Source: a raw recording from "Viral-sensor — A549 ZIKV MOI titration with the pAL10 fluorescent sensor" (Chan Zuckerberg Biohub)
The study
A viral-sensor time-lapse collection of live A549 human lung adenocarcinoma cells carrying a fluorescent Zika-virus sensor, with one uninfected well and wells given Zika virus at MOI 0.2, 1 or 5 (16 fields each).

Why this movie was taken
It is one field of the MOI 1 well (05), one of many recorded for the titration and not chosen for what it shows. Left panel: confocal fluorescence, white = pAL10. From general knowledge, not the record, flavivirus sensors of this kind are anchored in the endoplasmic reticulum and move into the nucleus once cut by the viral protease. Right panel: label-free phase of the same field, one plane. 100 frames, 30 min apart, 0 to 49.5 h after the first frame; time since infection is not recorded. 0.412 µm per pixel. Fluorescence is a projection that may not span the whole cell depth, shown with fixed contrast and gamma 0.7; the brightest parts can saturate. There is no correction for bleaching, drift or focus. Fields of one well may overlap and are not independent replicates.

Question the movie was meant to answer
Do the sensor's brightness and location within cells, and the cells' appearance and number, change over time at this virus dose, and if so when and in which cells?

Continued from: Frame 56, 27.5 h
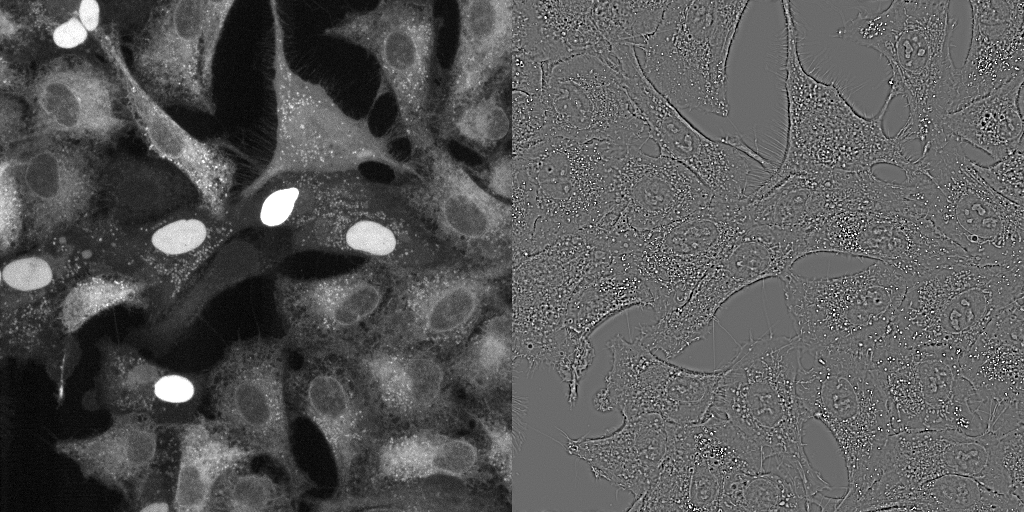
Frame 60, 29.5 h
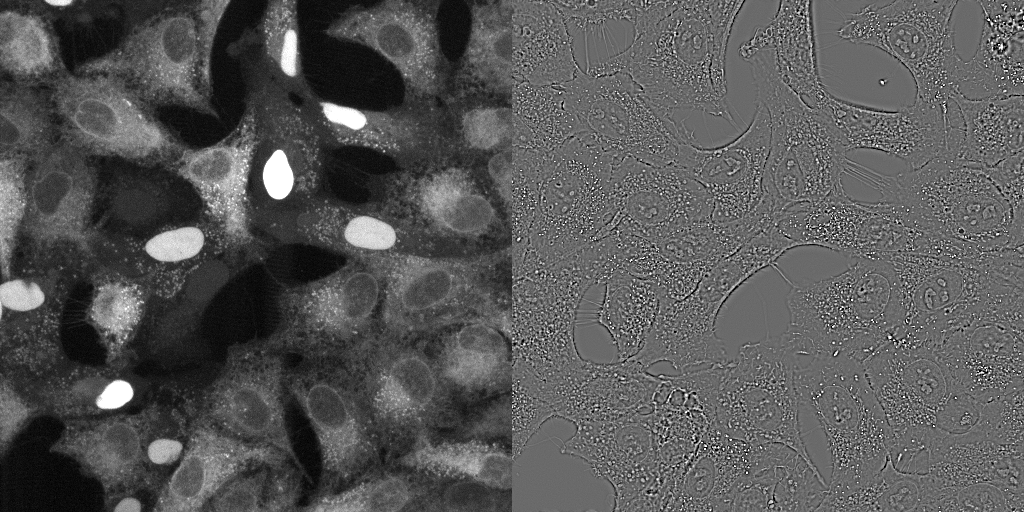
The top punctate responder was dividing, not dying: pAL10 left its nucleus at 27.5 h because the envelope opened at mitosis, which settles the earlier ambiguity. The cell rounds at 28.0 h, splits into two smaller cells by 28.5 h, and both daughters hold bright, compact nuclei by 29.0 h, near saturation by 29.5 h as they spread. Such fast refilling suggests that soluble, already cleaved sensor is re-imported once envelopes reform, without new protease work. Both daughters keep puncta, so division turns one responder into two without new infection. Sensor cleavage therefore does not prevent division here.

The dim cell's nucleus exceeds its cytoplasm by about 1.4 times at 29.5 h, supporting weak cleavage in a low expresser. Its dim sister to the left, born at the 9.5–10.5 h division, begins to follow, its nucleus losing contrast with its rim and filling by 29.5 h.

A responder moves in from the lower edge, and large phase vacuoles appear beside its nucleus from about 29.0 h. Zika can swell ER into vacuoles in other cells (PMC6971992), but the cell owning these is uncertain. The spindle cell retracts its tail and respreads with a dark nucleus, and most lower-right nuclei stay dark.

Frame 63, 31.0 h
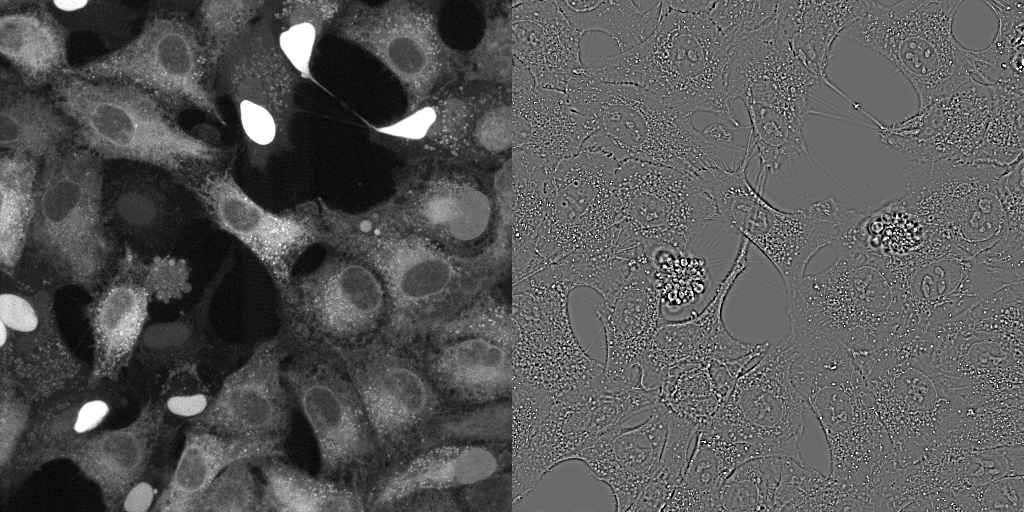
Two pAL10 responders die together, the first clear cell loss after sensor release here, and they are sisters. The granular cells on either side of the highly expressing cell, born from the division at 12.0–12.5 h, are still spread, with smooth bright nuclei, at 30.0 h. By 30.5 h both have collapsed into blebbing masses with shrunken or lobed nuclei, and by 31.0 h they are compact clusters of round bodies without bright nuclei. Rapid blebbing fits apoptosis, though other lytic death is possible; pAL10 has probably dispersed or leaked as nuclei and membranes failed. Death follows their weak nuclear gain by about 11–12 h. Their synchrony, after paired release, points to something shared before they separated, such as an inherited infection.

Release alone does not set the moment of death: the highly expressing cell responded earlier and survives, withdrawing from the gap.

New cells are also crossing the threshold. A cell just right of the right corpse and one at the far lower right fill their nuclei evenly between 30.0 and 31.0 h. The left dim cell's nucleus reaches about twice its surroundings by 31.0 h, following its sister within about 2 h. The spindle cell, nucleus still dark, stretches into vacated space.

The top daughters' saturated nuclei taper toward each other along a thin pAL10-filled strand, suggesting a persistent chromatin bridge or unfinished abscission. Most lower-right nuclei stay dark.

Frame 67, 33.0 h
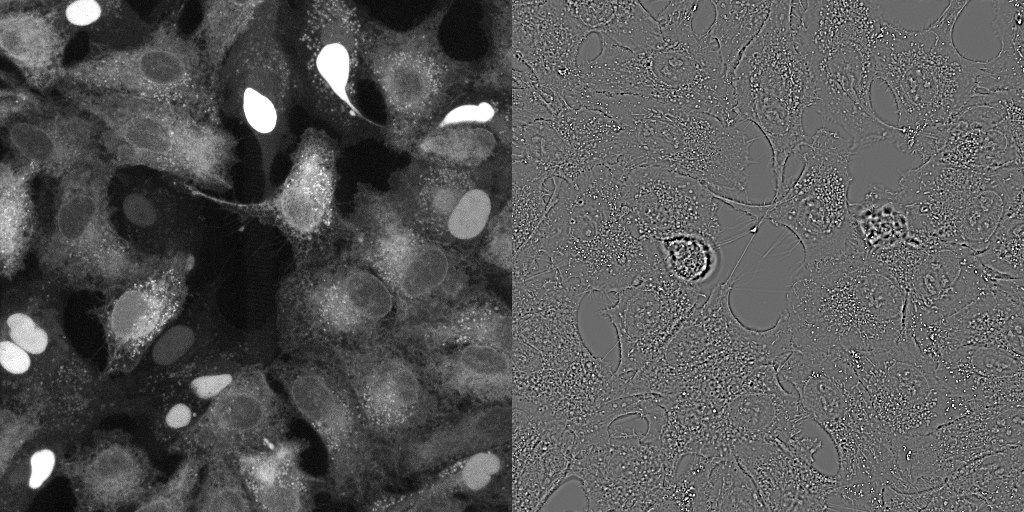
The top daughters finish separating, while the two dead responders break down further. The pAL10-filled strand between the daughters' nuclei thins through 32.0 h and no longer joins them by 32.5 h, as they pull apart. The left nucleus keeps a long tail, and the right one becomes lobed. This fits a chromatin bridge that stretched and broke, though late abscission is possible; neither daughter dies.

The left corpse loses its remaining pAL10 and changes from a cluster of blebs to a compact body by 32.5 h, while the right corpse's last labelled fragments disappear. Membrane rupture after apoptosis is likely, although material leaving the imaged plane could contribute.

Release continues in recently recruited cells. The cell beside the right corpse, filled at 31.0 h, keeps a nucleus well above its cytoplasm as its perinuclear signal dims. A punctate cell left of the gap loses its nuclear rim and fills evenly at 32.5–33.0 h, perhaps the next to respond. The spindle cell contracts and migrates into the gap, trailing a thin tail. Its nucleus briefly matches the cytoplasm, then shows its rim again, favouring thickening over cleavage. One of the far-left nuclei shows a cleft by 33.0 h. Most other lower-right nuclei stay uncut.

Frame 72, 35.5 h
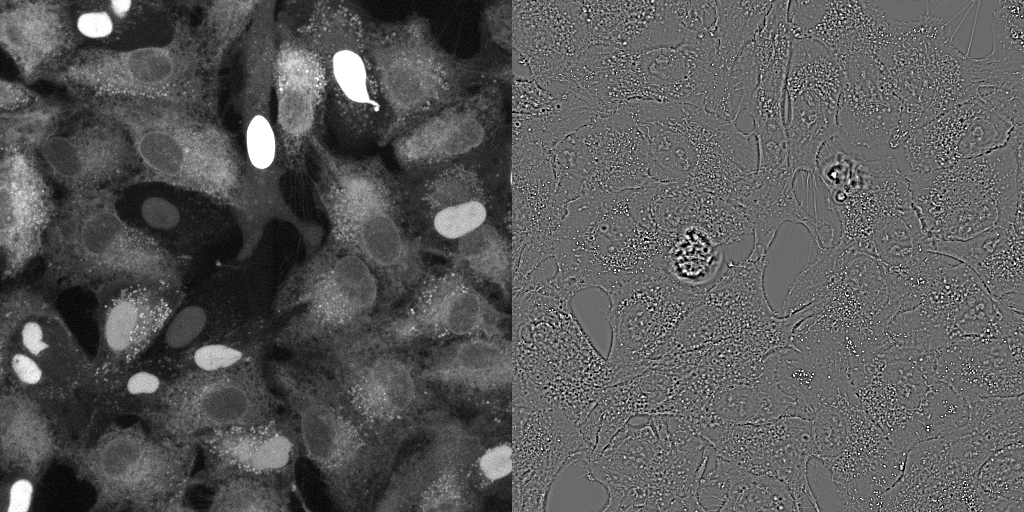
PAL10 release is now clearly recruiting further A549 cells. The punctate cell left of the central gap passes its surroundings at 33.5 h, and its nucleus reaches nearly 1.8 times them by 35.5 h; a cell near the lower edge also gains an evenly filled nucleus from about 33.5 h. Both leave puncta clustered to one side. Responses thus remain staggered; later infection or slower protease build-up could both explain this.

Early responders stay active. The highly expressing cell pushes a broad, forked lamella into the gap while its nucleus smooths into an oval. The left top daughter's nuclear tail shortens to a hook, as expected after a stretched bridge recoils, while its sister migrates out of view. The far-left nuclei, lobed at 33.5 h, become deeply notched by 35.0 h, and phase granularity there increases, probably perinuclear remodelling or early damage.

The spindle cell releases its tether and migrates away, its nucleus still rimmed and uncut. Labelled bodies reappear beside the shrinking right corpse at 34.0–34.5 h, so its earlier signal loss was not complete; some debris had probably left the imaged plane.

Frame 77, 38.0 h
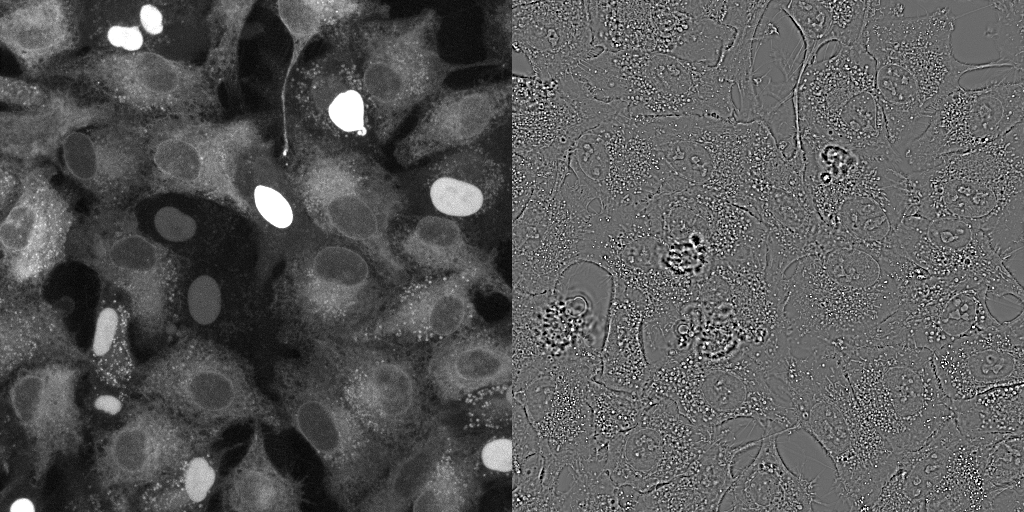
Two more responders die, and the far-left cell shows the order of failure. Its paired nuclei are crescent-shaped by 36.0–36.5 h. By 37.0 h they have lost most of their pAL10 while the cytoplasm brightens, and by 37.5 h the label is gone and the body has contracted into a thick-bordered mass. Nuclear contents probably escape first, followed by plasma membrane rupture. No daughters follow, unlike the redistribution at 27.5 h. Its nuclear lobing began at 33.0–33.5 h and so preceded death by about 4 h here, although notches in the granular cells had reversed. A responder to the right of the punctate cell left of the gap keeps a bright nucleus through 37.0 h, dims by 37.5 h and becomes an unlabelled corpse by 38.0 h.

The far-left cell survived about 19 h after its visible response, so time from release to death varies widely. The highly expressing cell still migrates into the gap, and the lower-edge responder's nucleus sharpens as its cytoplasm dims. The uncut spindle cell retreats upward, trailing a long tail. Most lower-right nuclei stay dark and rimmed.

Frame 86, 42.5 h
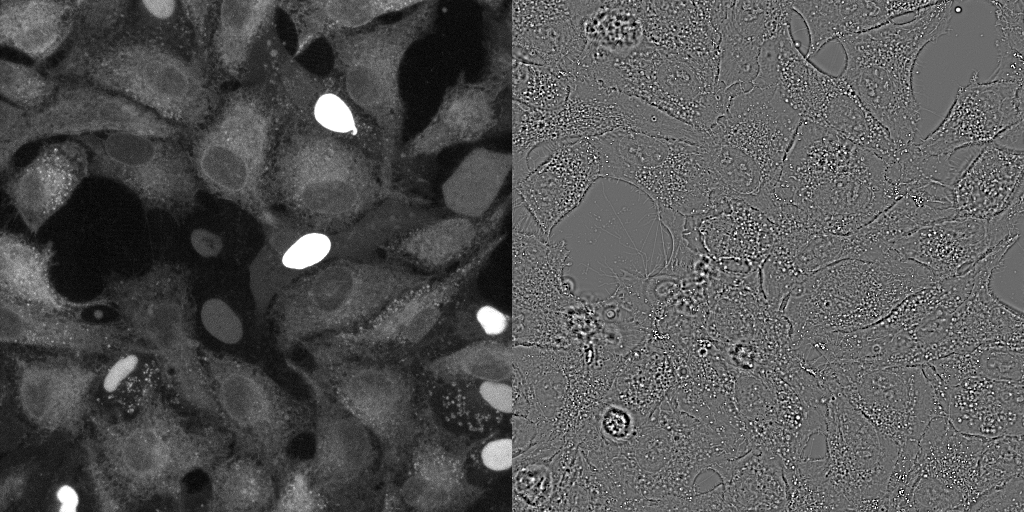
The responder near the right edge has lost its nuclear envelope barrier: its nucleus becomes notched by 41.0 h, and by 42.0 h pAL10 fills the whole cell evenly. At 42.5 h the label is still retained while the cell draws in, so its plasma membrane is probably intact. Both mitotic entry, as at 27.5 h, and early death, as at 37.0 h, start this way; daughters or leakage should decide.

Two other responders are lost. The upper-left pair of nuclei shrinks at 39.0 h and gives way to a blebbing, almost unlabelled mass by 39.5 h. This is the sister of the far-left cell that failed at 37.0–37.5 h, so the pair died about 2 h apart, roughly 19 and 23 h after visible release. The cell with a small nucleus at the lower left loses its label and rounds into a corpse by 40.5 h.

Beside the far-left corpse, surviving cells pull apart, opening a large gap crossed by retraction fibres; lost neighbour adhesion plus traction would explain this. One of the two low-expressing central cells shows a nucleus that shrinks and dims, possibly early failure, while its sister's stays smooth. The highly expressing cell still migrates with its nucleus saturated, about 29 h after visible release, and most lower-right nuclei show no gain.

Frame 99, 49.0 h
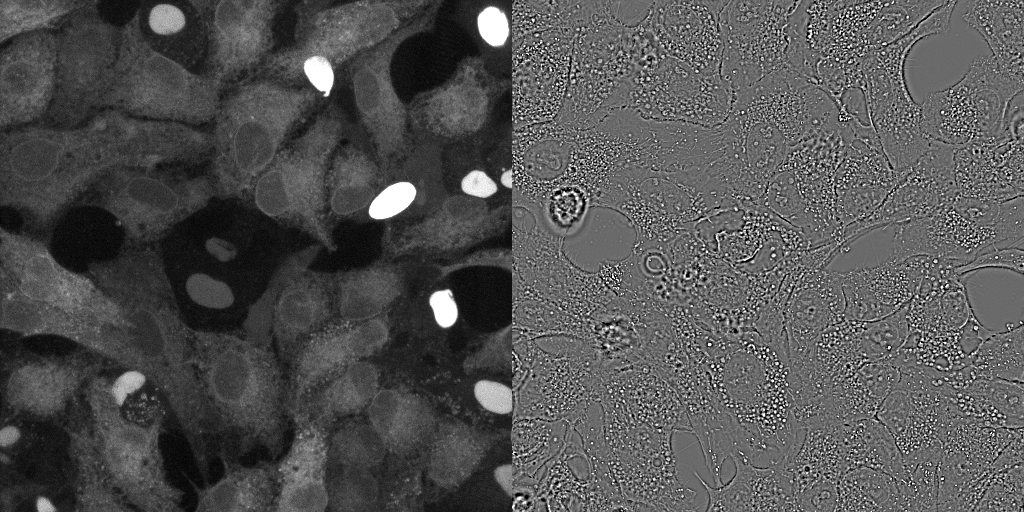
Uncut cells go through a burst of division: at least four round around a dark centre between 43.0 and 44.5 h, one between the top daughter and the highly expressing cell, one just below the highly expressing cell and two in the lower-right group. Each yields two cells without bright nuclei, and the upper pair keep dark, rimmed nuclei to 49.0 h. Late in the movie, neighbours of responders are still cycling.

The responder near the right edge was also entering mitosis, which settles the ambiguity at 42.5 h. It stays evenly filled and rounds by 43.5 h, becomes scalloped at 44.0 h, and leaves two bodies whose small bright nuclei reform at 44.5–45.0 h, probably daughters re-importing soluble, already cleaved sensor. Post-mitotic import of pAL10 therefore depends on prior cleavage, not on division itself.

A punctate cell on the upper rim of the left gap, distinct from the responder below it, breaks into labelled blebs by 47.0 h and is an unlabelled round corpse by 49.0 h. Its nucleus lost its rim and filled evenly at 45.5–46.5 h but never clearly exceeded the puncta-rich cytoplasm, so this death may be unrelated to protease activity, or weak cleavage was masked.

In the lower-left responder, the punctate cell that crossed the threshold at 33.5 h, puncta compact into a round mass with the nucleus curved against it, as perinuclear remodelling could produce. The shrunken central nucleus distorts without visible lysis. The highly expressing cell still migrates, about 35 h after release.

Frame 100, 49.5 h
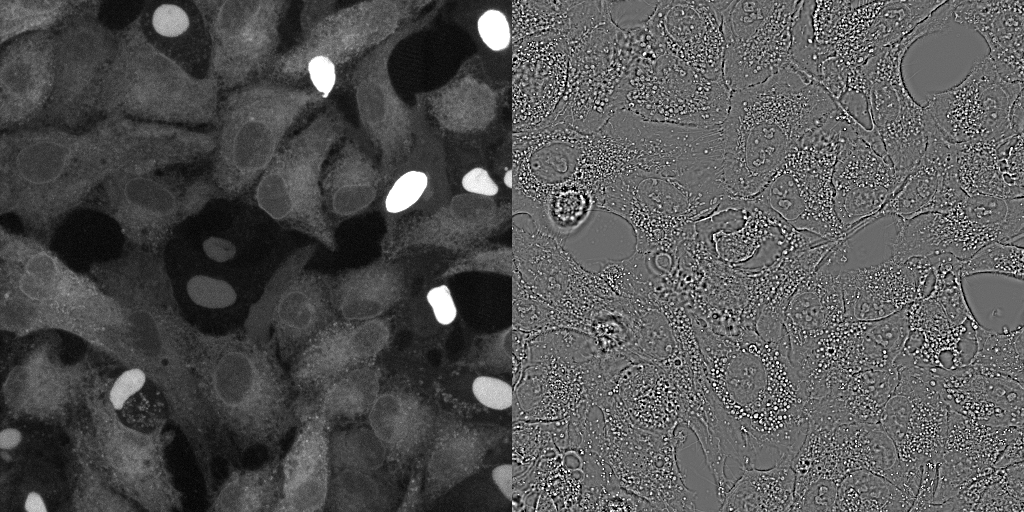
The culture ends mixed, and no cell visibly divides, dies or newly releases pAL10 in this last half hour. The lower-left responder's bright nucleus, briefly shorter at 49.0 h, is again a curved band about 19 µm long around the rounded, punctate mass. That is its length at 48.5 h, so this is a fluctuation rather than progressive bending. The lasting feature is the curve itself, as a firm perinuclear body would impose; it may be remodelled ER, though no viral marker shows this.

The highly expressing cell's saturated nucleus moves about 7 µm while most other nuclei shift by 2 µm or less, and it stays smooth, so it remains motile some 36 h after release. Just beside it, the two daughters of the uncut cell keep dark, rimmed nuclei. The rounder cell at the upper right draws in its edge, and its nucleus matches the cytoplasm; thickening explains that as well as early cleavage. The shrunken central nucleus stays dim, without visible lysis.

Across this field, release is staggered from about 13.5 h and is compatible with division and migration. Several responders die, others persist, and many cells never visibly respond, as expected from uneven infection, although infection was not measured directly.

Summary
The A549 cells hold pAL10 on an ER-like meshwork. In sensors of this type, viral protease frees the fluorescent part, which then enters the nucleus (PMC9640912). At 0 h about a dozen cells, mostly with rimmed, dark nuclei, occupied about 30% of the field. Division and migration raised coverage to about 80% by 26 h. The highly expressing cell showed sustained nuclear gain from about 13.5 h, as did a lower cell at similar times. Several upper cells followed at 16–19 h, low expressers at 27.5–31 h, and more cells at 30–35.5 h. Their cytoplasmic meshwork dimmed, leaving puncta beside the nucleus.

Responders kept migrating, and two divided (27.5–29 h and about 42–45 h). Others died: two sisters together at 30.5 h, two at 37–38 h and two more at 39–40.5 h, losing nuclear and then cellular label. Cells with dark nuclei also divided, at least four of them at 43–44.5 h, moved into gaps and made up most of the field at 49.5 h. Release is therefore compatible with motility and division, while survival afterwards varies widely.

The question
Partly answered. Location changes clearly: nuclei are mostly dark at 0 h, bright nuclei stand out by 15.0 h, about seven responders are present at 26.0 h (only two or three nuclei largely saturated), and responders remain a minority at 49.5 h. Total brightness is less certain: mean field signal rises with coverage, median signal over cells falls, saturation hides nuclear gain and bleaching is uncorrected. Cell number rises despite deaths, through division and immigration; corpses are plain at 33.0 h, and notched or curved nuclei appear in some responders. In sampled frames of two uninfected fields and one MOI 0.2 field, interphase nuclei stayed dark and rimmed, and no corpses were seen in the uninfected field checked in phase. Another MOI 1 field gained bright nuclei by 15.5 h. This supports NS2B-NS3 activity, but infection was not measured, time zero is not infection time, and so few fields cannot establish a dose effect or show that virus caused the deaths.

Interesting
1. Dividing responders spread pAL10 through the cell, and daughters quickly regain bright nuclei, while daughters of uncut cells stay dark. Released sensor is probably inherited, so bright nuclei may overcount infections (fairly confident). Lineage tracking with a chromatin marker and staining for viral RNA would test this; a chromatin marker would also show whether the strand between daughters at 31 h was a chromatin bridge.

2. Some responders' nuclei bend around a rounded, punctate perinuclear mass, most clearly in the lower-left responder in the last hours. Zika replication compartments cluster on one side of the nucleus in A549 cells, with features of an aggresome (PMC13288479), so remodelled ER or an aggresome is plausible. Aggregated sensor or vesicles are also possible, and a few uninfected cells carry bright puncta too (low to moderate confidence). Staining for double-stranded RNA, NS3, ER and vimentin, with correlative electron microscopy, would distinguish them.

3. Timing runs in families. Three sister pairs, born at 9–12.5 h before any visible release, each crossed the threshold within about 2 h of each other. One pair died together about 11 h after release, one pair 2 h apart at about 19 and 23 h, and the low-expressing pair survived to the end, as did the brightest cell at about 36 h. Infection inherited from the mother, or a shared cell state, may set both release and survival (pattern fairly confident in three pairs, cause unknown). Tracking many lineages, with viral RNA measurement, caspase and membrane-integrity reporters, protease inhibition and mock-infected controls, would separate these.

